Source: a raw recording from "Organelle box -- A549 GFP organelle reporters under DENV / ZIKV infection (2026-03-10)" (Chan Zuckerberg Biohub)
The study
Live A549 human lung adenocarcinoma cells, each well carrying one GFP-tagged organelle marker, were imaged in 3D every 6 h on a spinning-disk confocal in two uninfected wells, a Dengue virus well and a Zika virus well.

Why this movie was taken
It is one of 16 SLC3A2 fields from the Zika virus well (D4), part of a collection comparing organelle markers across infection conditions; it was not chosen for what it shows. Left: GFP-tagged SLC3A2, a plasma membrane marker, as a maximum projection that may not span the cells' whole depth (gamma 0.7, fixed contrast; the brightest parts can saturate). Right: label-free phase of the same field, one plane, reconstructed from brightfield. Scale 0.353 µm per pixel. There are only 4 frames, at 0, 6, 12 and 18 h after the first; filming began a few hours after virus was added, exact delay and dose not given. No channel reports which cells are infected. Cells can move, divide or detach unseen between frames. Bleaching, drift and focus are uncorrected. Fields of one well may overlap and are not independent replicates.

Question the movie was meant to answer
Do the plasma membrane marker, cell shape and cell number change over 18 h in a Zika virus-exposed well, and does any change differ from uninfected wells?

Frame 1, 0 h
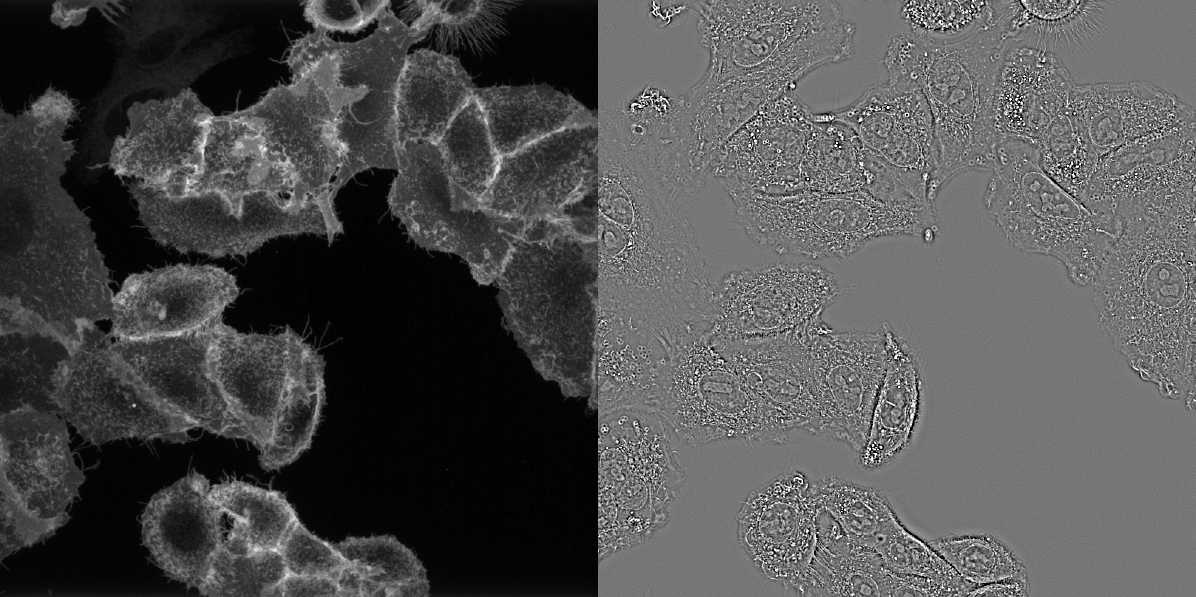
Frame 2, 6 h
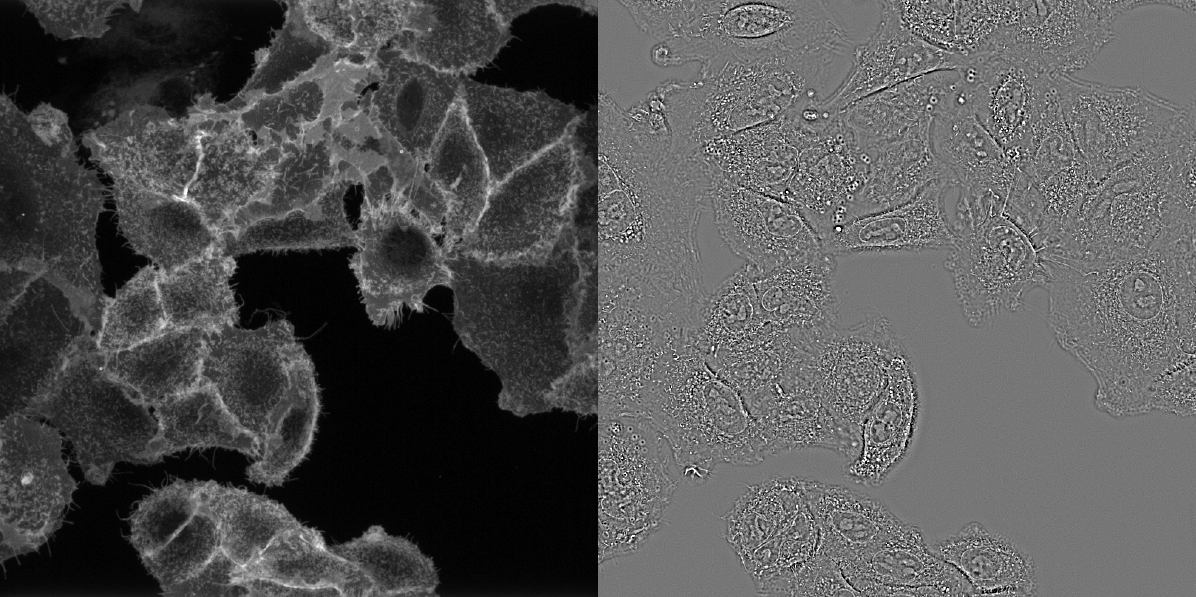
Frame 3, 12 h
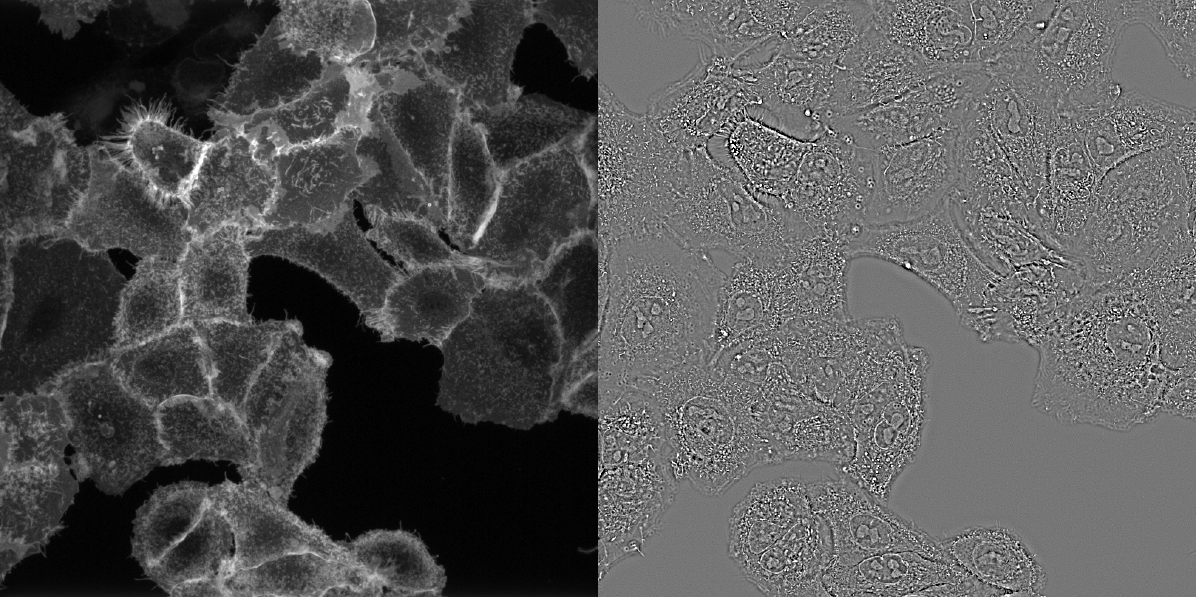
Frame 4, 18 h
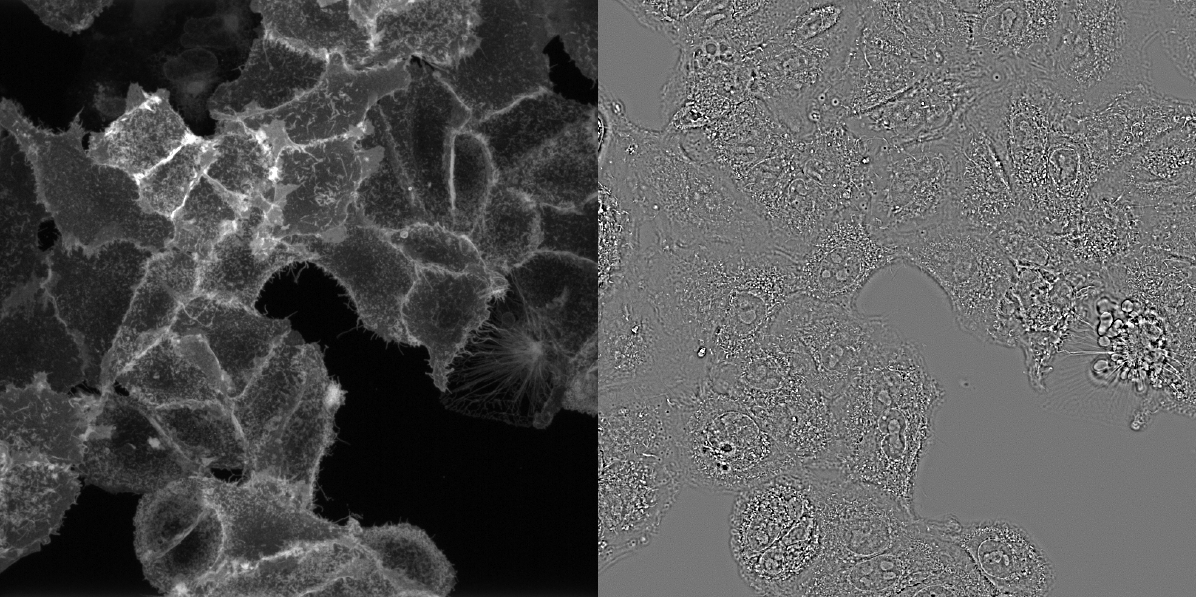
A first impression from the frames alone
The dying cell leaves an SLC3A2-positive star of fibres while its obvious blebs carry little marker. At 12 h the cell is broad and attached. At 18 h phase shows a cluster of round blebs, but SLC3A2 shows mainly fine fibres radiating over the former footprint. If real, the marker was left behind in adhesive fibres instead of going into the blebs, which would fit SLC3A2's known association with integrins. Alternatively the blebs rise above the projected depth or have lost GFP signal after membrane failure. Apoptosis is the likeliest death mode; a vacuolating, paraptosis-like death is possible.

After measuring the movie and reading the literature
Dying cell leaves a star-shaped membrane footprint
One lung cell in a Zika-exposed well shrank and bubbled as if dying, leaving a star of thin membrane threads over the area it used to cover, which looks like a known 'footprint of death' and does not show that this surface protein is kept out of the bubbles.

The decisive tests for marker sorting, a z-stack and a general membrane dye, cannot be run here, nor can tests of death mode or infection. What follows concerns form.

Seen: in one cell of the main movie, a broad attached cell at 12 h was replaced at 18 h by a ragged bleb cluster in phase and a star of SLC3A2-GFP fibres converging on a hub. The sheet broke into fibres with bare gaps (5th percentile 13.7 to background) and radial texture (gradient ratio 1.12 to 3.91). The fringe sits 4-5 px inside the 12 h edge, and outer fibres match phase, though correlation nearer the hub is within the null. These are threads drawn out as the body withdrew, not outgrowths.

Counts: seven bleb-cluster bodies were picked by eye, all from one Zika well. Three have fibrous or radial footprints (this cell and two in ZIKV_12) and one a sheet-like remnant. Bleb labelling is split: three bodies have clearly labelled blebs, four mostly or wholly lack outlines. Thus dim blebs do recur, against a simple 'all blebs are bright' reading.

Does this mean sorting? The best available comparison says not generally. In the ZIKV_12 cell with blebs and fibres on bare substrate, blebs read mostly 5-11 and most thin fibres 4-6 above background, with a few thicker strands brighter. Blur dilutes thin fibres, so modest enrichment remains possible. In the main cell only one of five phase blebs exceeds the random-disc null, so they are uninformative; one GFP outline there has a rim excess similar to fibre prominence.

Could the projection cause it? The star, no: it is also in phase. The dim blebs, yes: the projection may not span the cells' depth, and at 12 h in ZIKV_12 a whole bleb cluster lies over ordinary flat-cell GFP. GFP loss or low expression would look the same. Four frames also hide the collapse itself.

SLC3A2 in fibres is not special to death or virus: living uninfected cells carry labelled retraction fibres. Apoptosis is inferred from shape. With one control field and no infection marker, nothing links the event to Zika, and automatic counting failed.

The dataset has no paper. The nearest paper opened, PMC12528690, describes apoptotic cells leaving thin, branched, substrate-bound membrane inside the old boundary, visible only at the base plane, including in influenza-infected A549 cells. What is left as new is the SLC3A2 label and the Zika-exposed well: a clear example of a known process, of modest interest.

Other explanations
1. SLC3A2 selectively held in adhesive fibres and depleted from blebs. For: 4 of 7 bodies have mostly unlabelled blebs; bright hub; footprints contain integrins. Against: labelled blebs in 3 of 7; blebs at least as bright per pixel as most thin fibres in ZIKV_12 and a similar excess in the main cell's one outline, though thin fibres are diluted by blur, so modest enrichment is not excluded. About 0.07.
2. GFP lost or quenched after membrane failure, or low expression in the body. Compatible with the 4 dim bodies; a transmembrane protein should not simply leak out. About 0.2 as main contributor to bleb dimness.
3. Paraptosis-like vacuolation. Most round objects project beyond the body, as surface blebs do; not excluded without markers. About 0.1.
4. Other lytic death. No integrity dye. About 0.1.
5. Mitotic rounding. A smooth mitotic-looking round cell with fibres exists (ZIKV_15); this body is a ragged bleb cluster. About 0.03.
6. Fibres of neighbours or display artefact. Some fibres join the left neighbour; radial convergence and phase counterparts argue against this for the fan. About 0.03.
7. Zika caused the death: cannot be tested here.

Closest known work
NEAREST, OPENED: PMC12528690 (Nat Commun 2025, 'footprint of death'). Same: retracting, blebbing apoptotic cells leave thin branched membrane on the substrate, inside the original boundary and only at the base plane; about 80-99% of apoptotic cells in four lines; also A549 infected with influenza A, 19-24 h after infection (Fig. 5c caption suggests similar images; figure not seen); adhesion proteins including integrins present. Differs: influenza and drugs, membrane dye and annexin V. My text search for Zika, SLC3A2 and CD98 returned no passage naming them; its supplementary protein list was not seen. Left as new: only the SLC3A2-GFP label and the Zika-exposed well.
NOT OPENED (search abstracts only): PMC5674152 (integrins and migrasomes on retraction fibres of living cells); PMC3879186 (SLC3A2-integrin association; no dying cells); PMC9947010 (CD47 and calreticulin redistribute on apoptotic membranes; other proteins); PMC9555206 (Zika vacuoles, paraptosis in neural progenitors; no footprint).

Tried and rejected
Automatic detection of blebbing cells by local phase contrast failed: it flagged many healthy cells, so bodies were picked by eye, without blinding, and no death frequency is given. My first reading, that four of five blebs were slightly brighter than their surround, is withdrawn: the random-disc null shows this is mostly within fibre texture. The GFP budget (fan plus hub 38% of the 12 h outline) is not used, because outlines are hand-drawn and neighbours overlap. ZIKV_15 bleb rims (56.5-58.7) against its sheet (about 14-17) show labelled blebs, but overlapping mass and uncertain cell ownership prevent a ratio. Rough 18 h cells in DENV_10 and ZIKV_4 were not footprints. Folders other7 and other10 appeared on disk unopened by me and were left unused.

